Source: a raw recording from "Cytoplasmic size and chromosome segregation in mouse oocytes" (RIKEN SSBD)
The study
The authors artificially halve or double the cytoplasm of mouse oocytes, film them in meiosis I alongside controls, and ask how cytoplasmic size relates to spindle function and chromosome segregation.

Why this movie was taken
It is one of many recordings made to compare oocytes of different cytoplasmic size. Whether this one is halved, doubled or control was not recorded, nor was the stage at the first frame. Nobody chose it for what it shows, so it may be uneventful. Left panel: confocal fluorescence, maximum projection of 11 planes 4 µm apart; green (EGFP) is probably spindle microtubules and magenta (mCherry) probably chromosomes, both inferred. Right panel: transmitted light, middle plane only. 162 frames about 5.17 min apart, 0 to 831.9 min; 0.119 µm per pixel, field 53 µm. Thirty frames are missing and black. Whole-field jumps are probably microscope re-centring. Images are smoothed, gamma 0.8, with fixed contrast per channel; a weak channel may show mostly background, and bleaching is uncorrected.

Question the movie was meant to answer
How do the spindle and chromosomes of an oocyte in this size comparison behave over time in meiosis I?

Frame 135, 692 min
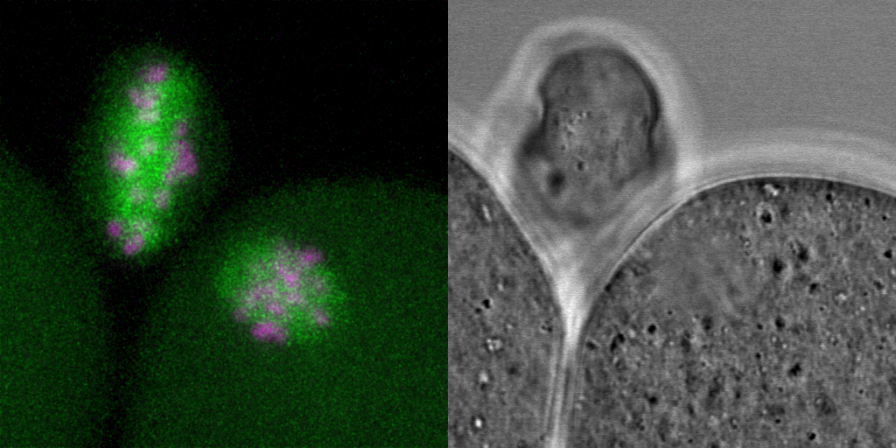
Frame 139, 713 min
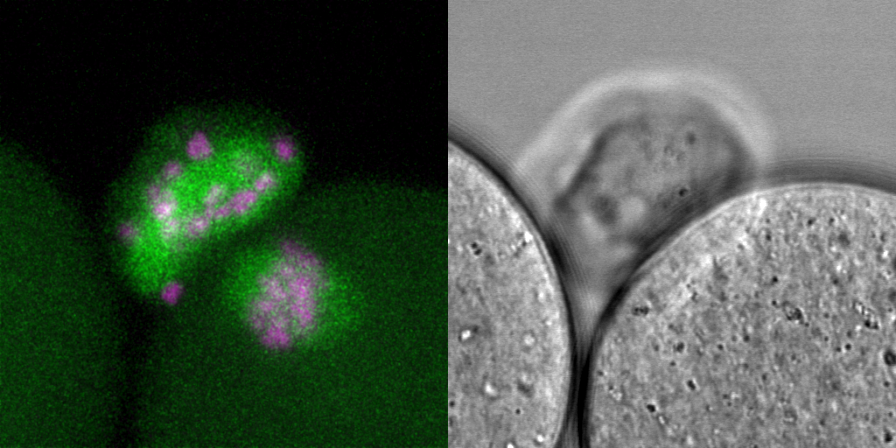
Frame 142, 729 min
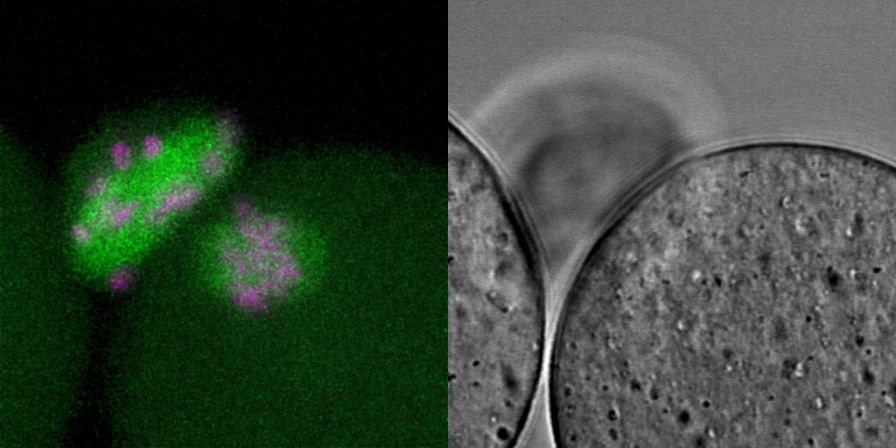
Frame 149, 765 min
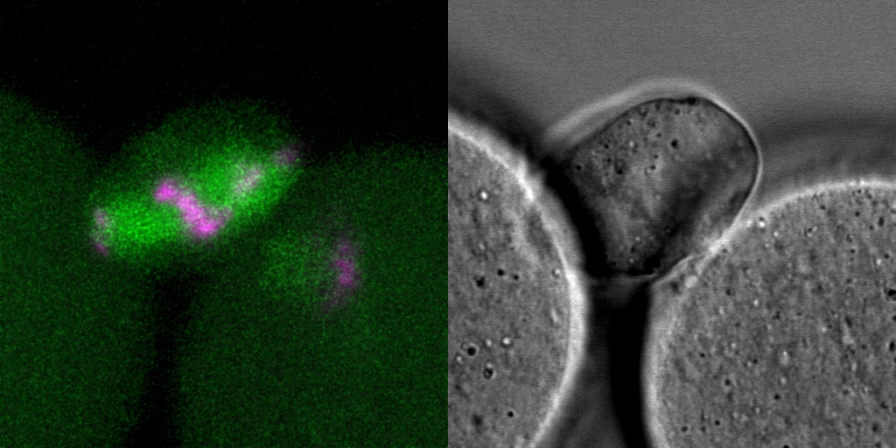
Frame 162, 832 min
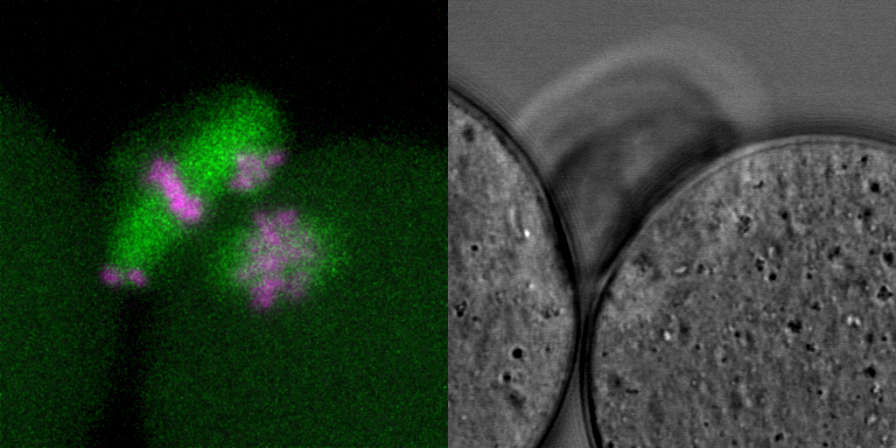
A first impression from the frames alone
The small polar body builds a longer and denser microtubule array than its large sister cell. From 687 min the polar body's array is clearly brighter than the oocyte's meiosis II spindle in the same projection. It measures about 22-28 µm, against 20-22 µm for the oocyte's spindle when seen from the side at 656 min. In many systems spindle size falls with cytoplasmic volume, so the order here is unexpected, and it bears directly on the study: two cells from one division hold similar chromosome numbers in very different volumes. One possible cause is unequal inheritance: at 574-615 min the furrow waist lies nearer the oocyte's chromosomes, so most of the central spindle lies on the polar-body side. Weak pole focusing or loss of length control in the polar body is another guess. The oocyte's spindle is foreshortened after 672 min and may be dimmer because of depth.

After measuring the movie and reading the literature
Tiny polar body shows a brighter, longer spindle
In one recorded mouse egg cell, the tiny discarded polar body formed a microtubule spindle that looked brighter and longer in projected images than the spindle of its much larger sister; a second polar body looked brighter but not longer, and there depth in the sample could explain the difference.

Not tested, said first: true 3D length, total microtubule mass, and cause. A depth-matched repeat was tried and failed. What follows rests on one sister pair, with one weaker comparison.

The mouse oocyte divides so unequally that its products carry similar chromosome sets in very different volumes. If spindles shrink with cytoplasm, the polar body should have the smaller one. In this recording it does not. From frame 134 its array is brighter than the oocyte's in 23 of 23 measurable frames, median ratio 1.60. In the 8 frames where chromosome brightness matches within 20%, it is brighter in 8 of 8, ratio 1.54, so focus alone is an unlikely cause. Before frame 130 the order is the reverse (brighter in 1 of 6), while the polar body is out of focus. In late frames its chromosomes are brighter too, so those frames do not count as depth-controlled.

It is also longer. In the 3 frames where the oocyte spindle lies nearly side-on (154, 155, 160) the polar body array measures 28.6-30.2 µm against 17.6-18.7 µm, or 23-26 against 14.5-16.3 µm along the plate normal. Earlier, in frames 130-133, it was longer in 0 of 3. Projection can shorten the oocyte spindle, and some tilt may remain.

The second movie with a polar body (L14) weakens the case. Its array is brighter in 34 of 34 frames (1.58), but its chromosomes are brighter still (1.94) and no frame is matched, so depth could explain it. It is longer in 8 of 19 clean frames, and in none of the 11 from 134 to 150. L8 did not divide in the frames viewed and L36 divided into two large cells.

Why brighter? About half or more of the telophase central spindle lies on the polar-body side in the main movie, 66-77% in L14; in a far smaller cell that would give a high concentration. This is inference. Polar-body cytoplasm is not visibly enriched in the main movie, and the probe is unrecorded: if it binds microtubules, as EGFP-Map4 does (PMC7253481), the probe itself may be concentrated. Why longer? Array length rises with cell extent (Spearman 0.86, 18 frames), partly circular because both are read from green. L14's round polar body, without a consistently longer array, agrees.

The source abstract does not mention polar body spindles; the full paper was not available. The nearest paper opened is PMC4728387: ooplasmic components, not volume, set meiotic spindle size. What remains new is one direct sister-to-sister comparison, in projection.

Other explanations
(1) Depth or scattering dims the oocyte spindle: main movie 15% as the main cause (8 of 8 red-matched frames against it), though green may be attenuated more than red. In L14 it is a sufficient explanation (red ratio 1.94, green 1.58).
(2) Foreshortening makes the oocyte spindle short: true for many frames; does not explain 154, 155, 160 (3 of 3) unless residual tilt is large. About 15%.
(3) Probe effect, 25%, overlapping with the best explanation: the green marker is not recorded. PMC7253481 used EGFP-Map4, a microtubule-binding protein, in mouse oocytes; a concentrated probe could brighten or stabilise microtubules without more native tubulin. Not excluded.
(4) Different regulation in the PB (length control, pole focusing, kinase state), 20%: chromosomes stranded at both ends and unequal half-spindles, about 10 vs 14 µm, fit but do not discriminate.
(5) First reader's idea that the waist lies nearer the oocyte chromosomes: only weakly so in the main movie (near central), clearer in L14.

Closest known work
Nearest opened: PMC4728387 (passages read), mouse-pig germinal vesicle transfer; ooplasmic components, not volume, set meiotic spindle size. Same: spindle size need not follow cell volume. Differs: oocytes only; no polar body spindle in the passages read. Left as new: a direct comparison, in projection, of two sister spindles after one unequal division.
PMC7341875 (passages read): Nampt loss lengthens mouse MI spindles and enlarges polar bodies; no PB spindle measured in the passages read.
PMC4963123 (passages read): RGS2 and beta-tubulin in spindle and polar body; fixed staining, no size or brightness comparison in the passages read.
PMC7253481 (passages read): live EGFP-Map4 in MI and MII; no PB spindle in the passages read.
PMC12800424 (passages read): DNA-to-cytoplasm ratio in embryos; not polar bodies.
PMC3179692 (opened): no match for the polar body phrases searched.
Not opened: Good 2013 and Hazel 2013 (spindle scaling with cytoplasmic volume in Xenopus), cited in PMC4728387.

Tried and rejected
Depth-matching in L14 was attempted and came out against the claim (0 of 34 frames matched). A first waist search locked on to the ends of the central spindle; half-maximum widths replaced it, but main 111, 112, 114 and other3 99-101 still lock on to ends and other3 111 fails, so they are unused. Circle fits gave an oocyte of about 52-58 µm in most frames; PB fits were unreliable, so no PB volume is claimed. Projected integrated green was not used as microtubule mass, since maximum projection under-counts end-on spindles. Automatic PB plate axes before frame 152 and in 153, 158, 162 were unreliable. Could the processing have produced it? Projection cannot make the PB array appear longer than it is, apart from blur, but can shorten the oocyte's; smoothing, gamma and fixed contrast act equally on both cells; bleaching hits both in the same frame. Depth-dependent loss is the one processing or optical cause that remains. Frames are single time points, not averages; missing frames (about 5 min each) cannot create it. Ten literature searches, open papers and title/abstract words only, found no measurement of first polar body spindle size against its sister oocyte.

